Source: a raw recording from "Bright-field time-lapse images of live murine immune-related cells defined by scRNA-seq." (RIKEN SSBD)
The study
The depositors filmed single live mouse cells in bright field, then isolated each with an automated cell picker and assigned its type by single-cell RNA sequencing. One set covers three cell lines (T cell, leukemia, hematopoietic progenitor), apparently imaged as a mixture (inferred from the file name); another covers primary blood CD4+ T, CD8+ T and B cells.

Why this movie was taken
It is one of many recordings in a collection linking label-free images of live cells to sequencing-defined types; it was not chosen for a particular event. The central cell was typed as the T cell line. Greyscale transmitted light, Nikon Ti2-E, 20x objective, one focal plane, no fluorescent marker; brightness is optical contrast and depends on focus. 30 frames, 1 min apart, 0 to 29 min. Field 32 x 32 µm, enlarged 4x (bicubic) to 400 x 400 px, 0.08 µm per pixel; native sampling was 0.32 µm, so enlargement adds no detail. Contrast is fixed; no frames were dropped or averaged. The crop appears re-centred on the cell each frame (inferred), so travel cannot be read, and neighbours or debris may shift because the crop moves. Any other cell is of unknown type. No treatment or stimulus is recorded; medium, temperature and substrate are unknown.

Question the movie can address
How, if at all, do the outline, size, surface and internal texture of this cell change over 29 min?

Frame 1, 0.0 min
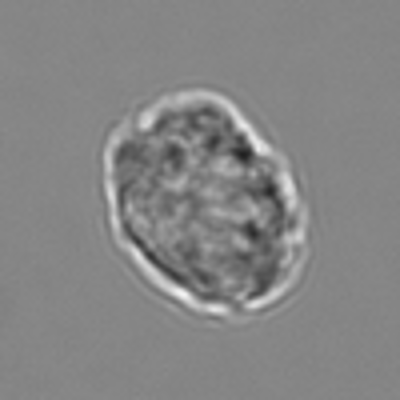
This is a single mouse T-line cell, typed afterwards by sequencing. A cultured T cell of this kind has a large nucleus in a thin layer of cytoplasm holding mitochondria, vesicles and lipid droplets. Beneath its membrane lies an actin cortex, which myosin II tightens. Where the cortex is strong, tension rounds the cell; where it weakens or detaches, pressure pushes out a bleb, and branched actin can instead drive a broader protrusion. Without a label, contrast comes only from refractive index and focus, so the film can test how shape and texture change over 29 min but not which molecules act.

The cell now appears intact and is not a relaxed sphere. Its body is a blunt oval, roughly 14 by 18 µm, with a continuous sharp boundary. One end bulges as a rounded lobe set off by a notch on one flank and a shallower shoulder on the other, suggesting uneven cortical tension or a protrusion under way; one frame cannot say which. Small irregularities along the adjoining flank may be ruffles or little blebs. The interior is coarsely granular, with a few dense spots near the edge, probably organelles or droplets, and no nuclear outline can be drawn with confidence.

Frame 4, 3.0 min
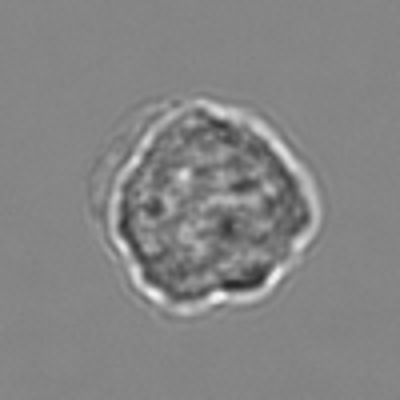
The T cell is actively remodelling its surface: within three minutes it has lost its oval outline and end lobe and become a compact, angular body about 16 to 17 µm across. The lobe was therefore probably a short-lived protrusion, although an unattached cell rolling over could also make an oval look round.

New deformations replace it. At 1 min a broad, faint fringe with nested edges stood off about a quarter of the outline, roughly 13 to 15 µm of it. It was no longer distinct at 2 min, and a similar fringe is now back on the same side, reaching 1 to 2 µm beyond the body. Its breadth, low contrast and lack of granules fit a thin actin-driven veil better than a single bleb. In mouse T cells depleted of Arp3, blebs were only about 3 µm across, expanding in about 19 s and retracting in about 32 s, whereas control cells extended lamellipodia instead (PMC7028084). On the opposite side, notches appeared by 2 min and still separate low bulges, as expected if myosin tightens some stretches of cortex while pressure pushes out weaker ones. Blebs that brief would come and go between frames a minute apart.

The granules cannot be matched between frames, so organelle movement, rolling and focus remain inseparable. The boundary stays continuous, with no sign of rupture.

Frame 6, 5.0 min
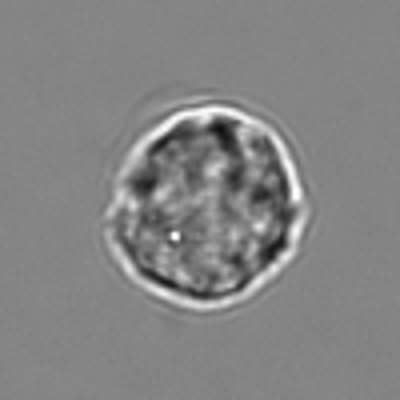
The T cell pushes out another broad lobe and reabsorbs or reshapes it within two minutes, so its cortex keeps shifting between local weakening and tightening. At 4 min a dome about 10 µm wide bulged between a notch on one flank and a shoulder on the other. By 5 min the body is nearly round, about 16 µm across, with small indentations on both flanks close to its equator. A myosin-rich constriction moving away from the lobe tip, as described in other migrating lymphocytes, could link these shapes, but so could new contractions or rolling.

The thin fringe beside the cell persisted at 4 min and is now only a faint edge, so that veil or bleb has probably withdrawn or left focus.

A ring about 6 µm wide was complete inside the outline at 4 min and is gone by 5 min. It was not entirely new: a bright arc with a darker area beneath it lay in the same place at 3 min, so the structure outlasted a single frame. A membrane fold or lobe facing the objective, or an internal boundary such as part of the nuclear edge, could each look like this, and its loss could be a focus shift. The new bright spot is probably a refractile granule or droplet entering focus.

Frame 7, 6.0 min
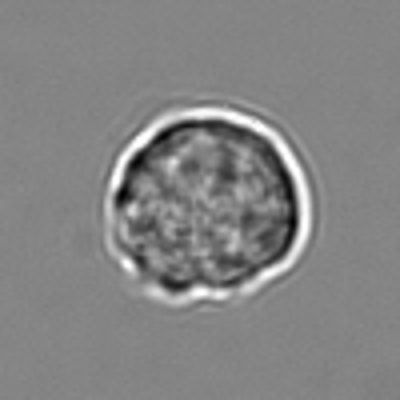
The T cell now has a large, smooth cap, while the contracted-looking part of its surface is mostly confined to one end. There, two notches surround a low bulge 3 to 4 µm wide at one pole, with a flattened shoulder beside them. The indentations that sat near the equator at 5 min have smoothed, although one flank still shows a break in the rim and a bright granule close to where its indentation lay.

This arrangement resembles a travelling constriction, in which myosin-tightened cortex gathers at the rear and leaves smoother, pressure-rounded membrane behind it. The movie gives that idea little support, however: to become the polar notches, the equatorial furrows would have had to slide at least 5 µm along one flank, and farther on the other, within a minute. Fresh contractions at the pole, or a cell rolling over, explain it at least as well.

The body remains about 16 µm across, so the cell has changed shape without obvious swelling or shrinkage. The refractile spot has vanished and the granules look finer, but the rim has also thickened and become much more contrasted since 4 min, so a focus shift or a change in the cell's height could explain these changes without any organelle movement.

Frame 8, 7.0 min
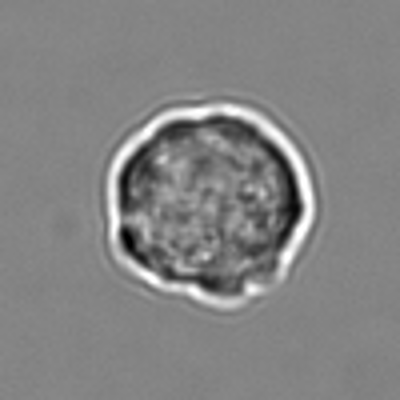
The T cell has lost the smooth cap it showed a minute ago, and its cortex now deforms in several places at once. Shallow dents break the formerly rounded pole, one flank has become angular and the opposite flank is slightly indented. The smooth-front, contracted-rear pattern has not lasted, which further weakens the idea of a travelling constriction and points instead to scattered, short-lived contractions, in which patches of actin and myosin probably tighten while pressure rounds out the membrane between them.

The most uneven stretch still holds a low bulge about 4 µm wide between two notches, now roughly 4 µm farther around the edge. Both notches seem to have shifted the same way, which could mean the cell turned by about 30°, but a new bulge beside the old one would look the same, and the granules cannot be matched well enough to decide. Next to the deeper notch, a faint-edged corner may be a small bleb or fold.

The cell remains about 16 µm across, with no sign of swelling.

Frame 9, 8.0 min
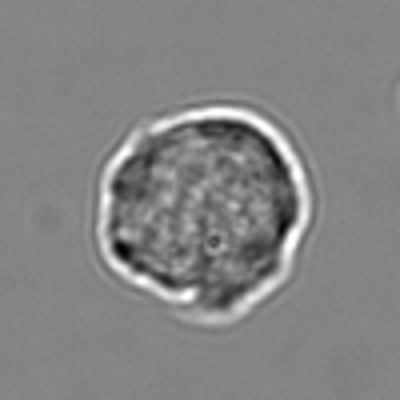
The T cell has expanded its most uneven stretch of surface. The low bulge now merges into the neighbouring corner, making one broader protrusion about 8 µm wide; the notch between them is gone, while the one on the bulge's other side has sharpened into a fold. The protrusion's faint outer edge overlaps that fold, as if a thin sheet or bleb lies above or below the body's edge. Pressure has probably pushed out weak membrane beside a contracted stretch, though actin-driven spreading is also possible.

Across the cell, a second bulge about 4 to 5 µm long has formed beyond a new break in the rim. Its smooth, granule-poor interior is bounded by a dark arc, which favours a bleb that organelles have not entered.

A dark patch near the rim and the persisting notch keep almost the same places relative to the cell centre, so local remodelling explains this minute better than rolling. The ringed spot inside is probably a droplet or vesicle coming into focus.

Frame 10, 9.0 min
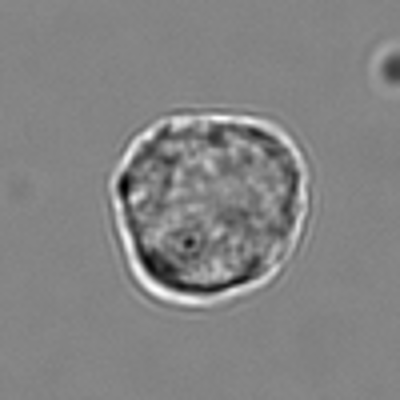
The T cell has retracted its broad protrusion and pulled its surface into a compact, blunt-cornered body. The fold and faint overhanging edge are gone, leaving a smooth convex rim, and the granule-poor side bulge is no longer distinct. Loss within a minute fits bleb retraction, in which actin probably regrows beneath the bare membrane and myosin draws it in. A thin actin veil could also have withdrawn.

The cell may have turned too. If the ringed spot is the same droplet, it shifted about 2.5 µm around the cell centre, and the dark rim patch could have moved the same way, so part of the smoothing may be folds rolling out of view. The bright granule beside that patch has swapped sides, so simple rigid turning does not explain everything.

The outline narrowed from about 17 to 15.5 µm, partly because the protrusion withdrew. The rim is also thinner, so focus may contribute, and this does not establish volume loss.

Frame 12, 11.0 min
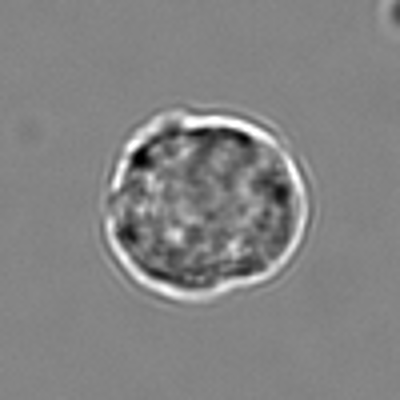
The T cell has smoothed its blunt corners into a broad oval, then deformed its cortex again at small, separate sites. Through 10 min the outline stayed faintly angular; by 11 min most of it is rounded, which suggests pressure and cortical tension are more evenly balanced there. A thin-edged bump about 3 µm wide, standing less than 1 µm out, has appeared beside a break in the bright rim, probably a young bleb or small ruffle. A shallow dent on the opposite side and another rim break on one flank may be local contractions or folds. None was distinct a minute earlier.

The ringed spot seems to turn into a broader dark spot and then a bright one, while staying within about 1 µm of the same place relative to the cell centre. If it is one droplet, it probably moved through focus, and the cell turned little in the image plane, so these changes are better explained by surface remodelling. Tilting remains possible. Width is still about 16 µm, with no clear swelling.

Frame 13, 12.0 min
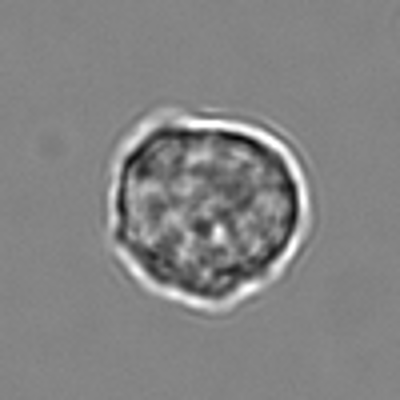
The T cell has extended its small bump into a longer, low protrusion and drawn its rounded outline back into straighter stretches meeting at blunt corners. The bump, about 3 µm long a minute ago, now continues along 5 to 6 µm of the edge as a faint, granule-free band outside a sharply outlined body. A shallow bleb spreading as membrane peels from the cortex would look like this, as would a thin actin-driven ruffle. Having lasted a minute, the bump is more than frame-to-frame flicker. On the opposite side, a blunt point has formed beside the dent, probably where pressure pushes between tighter patches of cortex.

The flank notch and the dent both lie 2 to 3 µm farther around the edge in the same direction, so the cell may have turned slightly. The bump's sharp end stayed put, however, which argues against rigid turning alone. The bright droplet cannot be matched securely, and the darker inner rim and weaker granules suggest a focus change. The cell still measures about 16 µm across, without clear swelling.

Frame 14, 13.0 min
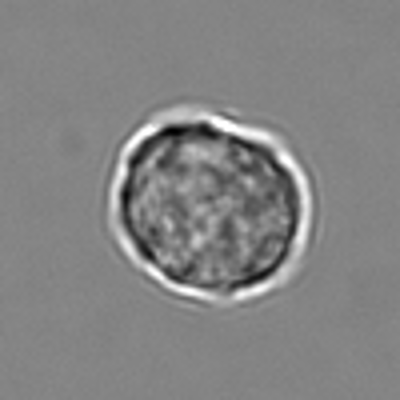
The T cell has shifted its low protrusion along its edge. The pale, granule-free band is still there, but its sharp end lies about 2 µm farther round, while a sharp rim has returned along the stretch where the other end lay. Membrane may be peeling from the cortex at one end as rebuilt cortex pulls it back at the other; an actin ruffle moving sideways, or a slight turn of the cell, could look similar.

The rest of the outline favours local remodelling over rigid turning. The blunt point on the opposite side has largely flattened in place, the dent beside it has filled out into a faint, shallow bulge, and the flank notch has smoothed while a weaker kink lies farther along. Beyond the band's sharp end, a formerly rounded stretch has flattened, probably under local cortical tension.

The bright droplet is no longer distinct and the granules look finer, so organelle movement cannot be separated from refocusing. Width remains about 16 µm.

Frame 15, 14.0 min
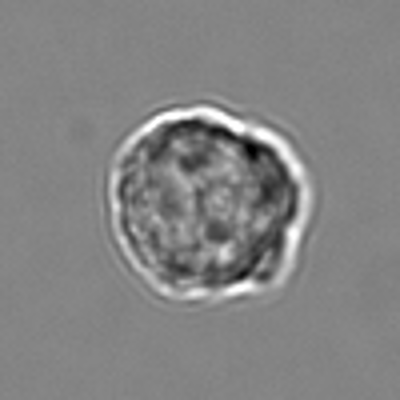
The T cell has pushed out a distinct new protrusion, probably a bleb, where only a faint, shallow bulge showed a minute ago. It spans about 6 µm of the edge and stands roughly 2 µm beyond a dark line that continues the curve of the body. That line could be the old cortex from which the membrane has peeled under pressure, or a fold seen edge-on. Kinks at both ends suggest firmer anchoring there. A small dark spot inside could mean that cytoplasm is already entering, although it could also be folded membrane.

The earlier pale band is gone, and the dark-edged body now reaches close to the band's former outer limit. Cytoplasm may have filled that space rather than the membrane simply retracting, though refocusing could mimic this. The neighbouring flattened stretch has sharpened into a notch over a dark patch, probably a contracted fold.

A dark spot about 2 µm wide beside a bright granule inside may be droplets or vesicles entering focus. Overall width remains near 16 µm.

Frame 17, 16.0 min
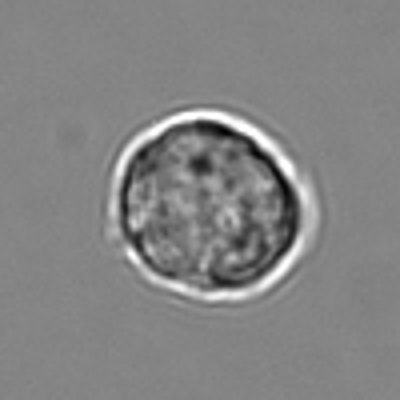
The T cell has absorbed its bleb within a minute and already begun two new, thinner protrusions. By 15 min the dark line at the bleb's base was gone and a smooth edge ran between that line and the bleb's former tip. This suggests cytoplasm entered as the membrane partly retracted, probably while actin and myosin rebuilt a cortex beneath it, though rolling could also hide a bleb.

By 16 min a pale, granule-free crescent about 6 µm long hugs the flank beside the old bleb, reaching about 1 µm beyond the rim. A fainter fringe borders a rim break on the opposite flank. Both may be shallow blebs or thin actin ruffles. Near the former bleb, curved lines now run just inside the edge; absent at 15 min, they are probably new membrane folds or a protrusion seen face-on.

A dark spot beneath one pole keeps nearly its place from 14 min, arguing against much in-plane turning if it is the same organelle. The body remains about 16 µm across.

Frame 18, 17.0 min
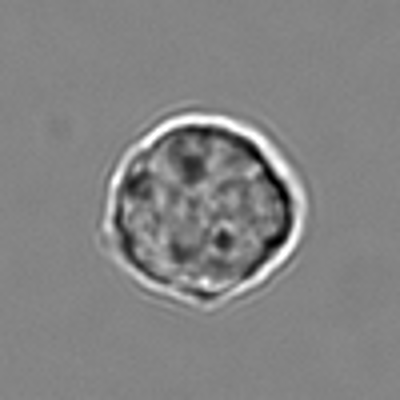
The T cell has withdrawn one of its two thin protrusions and drawn its outline to a point at one pole. The granule-free crescent is gone, leaving a continuous rim, as expected if actin rebuilt beneath a shallow bleb or a ruffle folded back. The fringe on the opposite flank persists only as a faint bump.

At the pole, a rounded edge has become a blunt tip between two nearly straight stretches. A pressure-driven bleb usually rounds outward, so this shape better fits taut cortex around a small actin ridge, fold or attachment, though none can be identified. The curved lines near the old bleb have vanished. A dark wedge now projects about 1 µm inward from that flank, probably a contracted fold, while a shallow, thin-rimmed bulge has appeared diagonally opposite.

The dark spot beneath the other pole has moved less than 1 µm but looks broader, and a ringed spot has darkened. Refocusing could explain both, while the first argues against much in-plane turning. Width stays near 16 µm.

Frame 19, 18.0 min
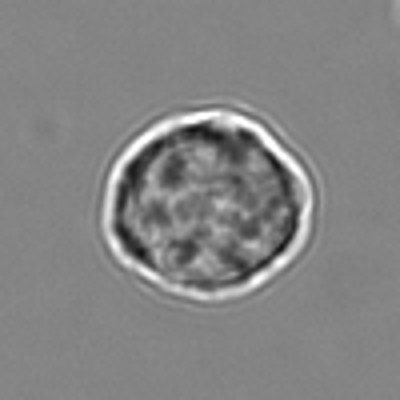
The T cell has relaxed its pointed pole into a smooth, shallow curve, while pushing the neighbouring flank outward as a low shoulder below a nearly straight stretch. The tip's loss within a minute fits a brief actin ridge or fold better than a stable attachment. The shoulder is probably pressure acting beside taut cortex. It emerges next to where the dark wedge lay, so that contracted fold has probably opened out. The fringe on the opposite flank has also gone, and a new break in the rim at the other pole lies over a dark patch, perhaps a fresh fold.

Turning may contribute more than at 17 min: three dark spots could have shifted about 1.5 to 3 µm the same way around the cell centre, equivalent to roughly 20 to 40°. A fourth hardly moved, however, and the ringed spot has lost its ring, so the matches are uncertain and refocusing could mislead. The cell is now slightly oval, about 15 by 16.5 µm, consistent with reshaping rather than swelling.

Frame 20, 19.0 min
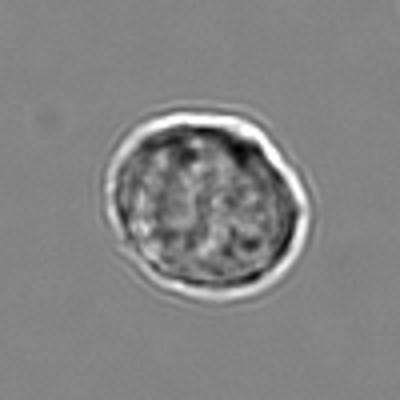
The T cell has turned slightly while tightening one stretch of its cortex and lifting its membrane on the opposite flank. The interior texture as a whole has rotated by roughly 12° within a minute. The rim break, shoulder, two dark spots and the dark patch under the rim break all shift about 1 to 2 µm the same way, so part of the change in outline is the cell turning rather than new deformation. Whether it was pushed by the medium or turned itself cannot be told.

Local remodelling is still needed. The dark patch has condensed into a wedge about 2 µm deep, and the straight stretch beside it now dips slightly inward. This supports the fold suggested at 18 min, probably drawn in by local actomyosin contraction. Beyond the dip, the shoulder has softened into a rounder curve, as if pressure were spreading over a longer stretch of edge.

On the opposite flank, the bright rim breaks at a small step, and a pale band about 4 µm long stands less than 1 µm outside a thin dark line, probably a shallow bleb or actin ruffle.

The rim and granules look different on one side, so tilt or refocusing may contribute. The cell remains about 15 by 16 µm, without clear swelling.

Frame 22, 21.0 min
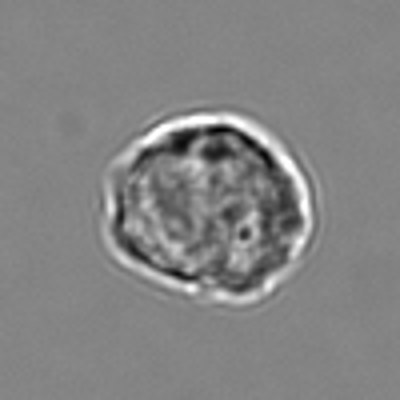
The T cell has opened out one contracted fold while its cortex buckles elsewhere. The dip over the dark wedge straightened by 20 min, and by 21 min that flank bulges gently outward with the wedge gone, suggesting local actomyosin tension relaxed. The pale band on the opposite flank disappeared by 20 min, as membrane probably settled back onto cortex. The edge beside it instead formed a blunt corner, which by 21 min has a granule-poor margin about 1 µm deep, probably a shallow bleb or ruffle.

At the far end, straighter stretches around a blunt bulge appeared by 20 min. Rim breaks now flank this low lobe, about 5 to 7 µm wide, consistent with pressure pushing between tighter cortical patches.

One dark spot gained a bright ring yet moved only about 1 µm per minute, so a droplet or vesicle probably changed focus and the cell turned little in-plane. Tilt remains possible. The body, about 15 by 16.5 µm, shows no clear swelling.

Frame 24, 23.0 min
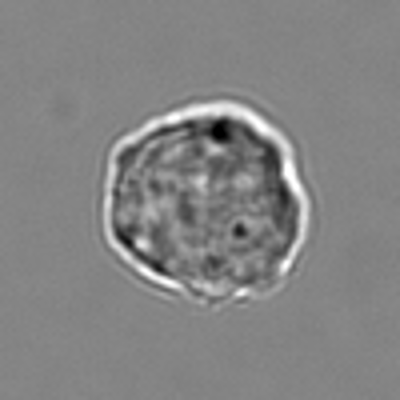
The T cell briefly evened out its surface, then deformed it again within a minute. By 22 min the lobe and rim breaks at the far end had merged into a smooth oval, suggesting the tight patches beside the lobe relaxed as pressure spread along the edge. By 23 min one flank is dented, blunt corners have returned elsewhere, and the far end carries two low, faint-edged bumps along about 8 µm of broken rim. The bumps may be small blebs or ruffles, while local actomyosin contraction probably draws in the dent.

The ringed dark spot stayed within about 1 µm of its place relative to the cell centre, so in-plane turning explains little of this. The spot under the opposite pole sharpened and came about 1 µm closer to the rim in the last minute. If it is one organelle, it moved independently, although tilt or refocusing could mimic that.

The body went from about 15 by 16.5 µm to about 16 µm across both ways, consistent with reshaping rather than swelling.

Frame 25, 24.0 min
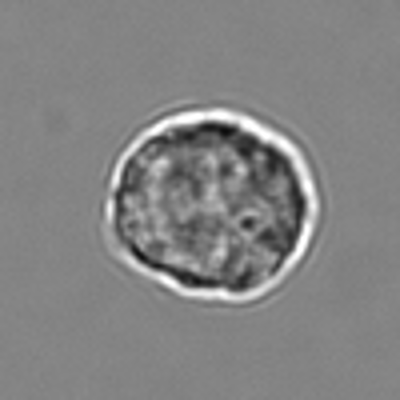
The T cell has smoothed its surface again within a minute, as it did at 22 min. The two low bumps at the far end are gone and the rim there is continuous, the dent on the flank has filled out, and the blunt corners have rounded. The bumps were probably small blebs or ruffles drawn back as actin rebuilt beneath them, while relaxing actomyosin let pressure push the dent outward.

The smoothing is incomplete: the edge beside the former bumps is now slightly flattened, with a small kink at the far end, and a faint margin less than 1 µm deep lies outside the neighbouring corner, perhaps a new shallow bleb or ruffle.

The ringed spot moved only about 0.8 µm relative to the cell centre, but it lies just 3 µm from that centre, so this equals a shift of about 13°, or nearly 2 µm at the rim. A slight turn of the cell is therefore possible and could have carried some surface features along, although it would not erase the bumps and dent. The compact spot under the opposite pole has given way to a broader dark band, and the inner rim has darkened around much of the cell, so tilt or refocusing probably contributes. The body is about 15.5 by 16.5 µm, without clear swelling.

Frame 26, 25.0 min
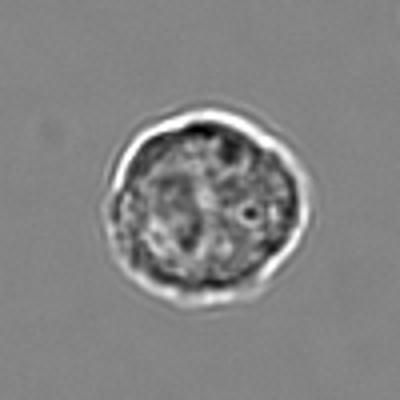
The T cell has broken up its smooth outline again within a minute, which continues the short-lived cycles of cortical tightening and release. On one flank, a new rim break marks the start of a low, faint-edged bulge about 6 µm long. Granules lie close beneath it, so cytoplasm may already fill a shallow bleb, though a ruffle is possible. On the opposite side, a rounded stretch has straightened, probably under local actomyosin tension. It ends at a small step, beyond which a pale band about 1 µm deep follows the edge.

The cell may also have turned: the ringed spot and two dark patches near the rim appear shifted about 10 to 20° the same way round, and the small kink noted at 24 min could be the present step. Turning would not readily explain the new bulge, however, and another dark patch barely moved.

The spot's ring has sharpened, and a darker area about 4 by 6 µm has emerged inside, so refocusing or tilt probably contributes; it cannot be identified as the nucleus. Width remains about 16 µm.

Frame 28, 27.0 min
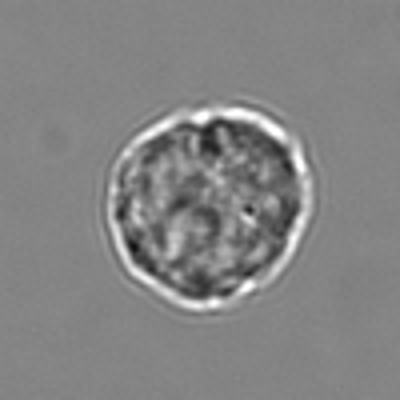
The T cell tightened one broad stretch of its cortex and released it within a minute, then began a fold elsewhere. By 26 min the flank that had been straightening was drawn into a flat, slightly concave edge about 9 µm long ending at a blunt corner, probably by local actomyosin tension. By 27 min it bows outward and the corner is gone, as expected if tension relaxed and pressure refilled it. A thin, pale margin beyond a new rim break there may be a shallow bleb or ruffle. The granule-poor band and low bulge seen at 25 min had already gone by 26 min.

A notch now indents one pole over a dark patch 2 to 3 µm deep. That patch moved about 2.5 µm around the cell over two minutes, and the interior texture as a whole matches best if the cell turned by roughly 25° in the same direction, continuing the turn suggested at 25 min. The ringed spot ended less than 1 µm from where it began and does not show this turn, but it was indistinct at 26 min. Slight turning, perhaps with tilt, therefore accompanies the remodelling; it cannot by itself flatten a flank and then round it out.

The spot's ring has become a one-sided bright streak, and a curved dark band, absent at 26 min, lies near the centre. Tilt, refocusing or a surface fold could explain both. Width remains about 16 µm.

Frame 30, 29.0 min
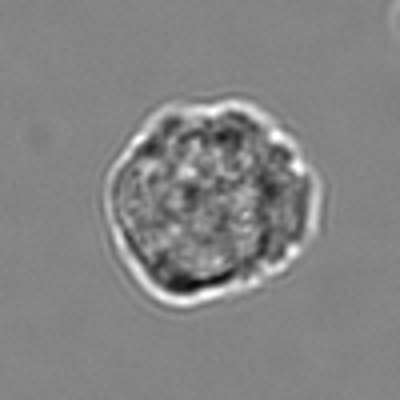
The T cell ends the film by pushing out a broad lobe while drawing in neighbouring cortex. The small rim break and faint bulge on one flank at 28 min had become, by 29 min, a lobe about 7 µm long between two kinks. A curved dark line 3 to 4 µm inside its edge could be contracted cortex left behind a bleb, or a fold. The cell widened by only about 0.8 µm along the lobe and narrowed by a similar amount across it, while its projected area hardly changed. Cytoplasm was therefore probably shifted from contracted regions into the lobe rather than added by swelling, and overlap may exaggerate the lobe. Averaged around the edge, this deformation is similar in size to those of the preceding minutes, although its kinks make it look more abrupt.

The nearby pole notch widened into a dip, and the opposite pole's flank flattened and crinkled over a dense band, suggesting actomyosin tightening. A smaller pale bump across the cell at 28 min withdrew within a minute.

The ringed spot stayed within about 0.5 µm of its place from 27 to 28 min, then was lost, so tilt or refocusing may contribute to the final change. Over 29 min the cell repeatedly deformed and recovered without lasting polarity, division, rupture or clear swelling; the cause of its textural changes remains unresolved.

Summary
A T cell's shape depends on the balance between internal pressure and tension in the actomyosin cortex beneath its membrane. Where the cortex weakens or detaches, a bleb can form; branched actin can instead push out a ruffle or veil. This T-line cell kept disturbing that balance without settling into a front and rear. It began as a lobed oval (0 min), carried a broad, thin fringe along about a quarter of its edge (1, 3 and 4 min) and was compact by 3 min. A smooth cap opposite a notched pole at 6 min suggested polarity but was lost by 7 min. Broad protrusions at 8 and 14 min were withdrawn or absorbed within a minute, the first with the largest change of outline in the film. A low, granule-poor band lasted from about 11 to 13 min. The cell then alternated between smooth outlines (22, 24 min) and dents, bumps, rim breaks and straightened flanks (23, 25, 26 min), and ended with a lobe between two kinks (29 min). Its boundary stayed continuous, with no division or rupture. Blebbing, ruffling and local contraction are the likely causes, but no molecule was imaged. Two other T-line cells in the collection also stay round and reshape their edge by a similar amount each minute, so this restlessness is probably ordinary for the line; one leukemia-line cell instead keeps an elongated, polarized form.

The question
The movie answers this partly. Outline and surface clearly changed: the cell went from oval (0 min) to nearly round (5 min), and protrusions, notches and folds came and went within one to three minutes (8–9, 14–15, 22–25, 28–29 min). Size changed modestly: after the initial 14 by 18 µm oval, the cell was mostly 15 to 17 µm across. Its projected area fell about 14% at 8–9 min, as a protrusion withdrew, and crept back up by about 15% between 17 and 28 min. One focal plane cannot turn this into volume. Internal texture looked different between frames, including a ringed spot that gained, lost and regained its ring, and the rim became much more contrasted between 4 and 6 min, but refocusing, tilt and organelle movement cannot be separated. The cell also turned a little: its interior rotated by about 12° at 18–19 min and again at 24–25 min, and probably farther by 27 min. Features that appeared or vanished within a minute exceed what such turning explains, so local remodelling is the main change.

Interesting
1. The cell repeatedly smoothed and deformed again, especially at 22–25 min. This could reflect pulses of cortical contraction and relaxation. I am confident of the shape changes, but not of any rhythm, because one-minute sampling is too coarse. Imaging every 1–2 s with labelled myosin and F-actin, with and without a ROCK inhibitor or blebbistatin, would test it.

2. Blebs or ruffles? At 14 and 29 min, a curved dark line inside a lobe could be old cortex left behind as membrane detached, or a fold. Against blebs, control mouse T cells formed lamellipodia, and only Arp3-depleted ones blebbed, with blebs about 3 µm across that lasted under a minute (PMC7028084). The broad fringe of the first minutes and the band of 11–13 min are wider or longer-lived than that, which favours actin-driven sheets or repeated blebs. Confidence in a bleb is moderate at 14 min and lower at 29 min. Membrane and F-actin labels in fast 3D imaging, with an Arp2/3 inhibitor, would show which protrusions start without actin.

3. The ringed spot rarely moved more than about 1 µm per minute, yet drifted nearly 3 µm, or about 40° around the cell centre, between 20 and 28 min. Part of this may be the cell slowly turning, but the spot and the dark patch under one pole did not always move together, so tilt or organelle transport may add to it. Confidence is low, because the spot's identity between frames is uncertain. Lipid-droplet and nuclear dyes with z-stacks would test this.

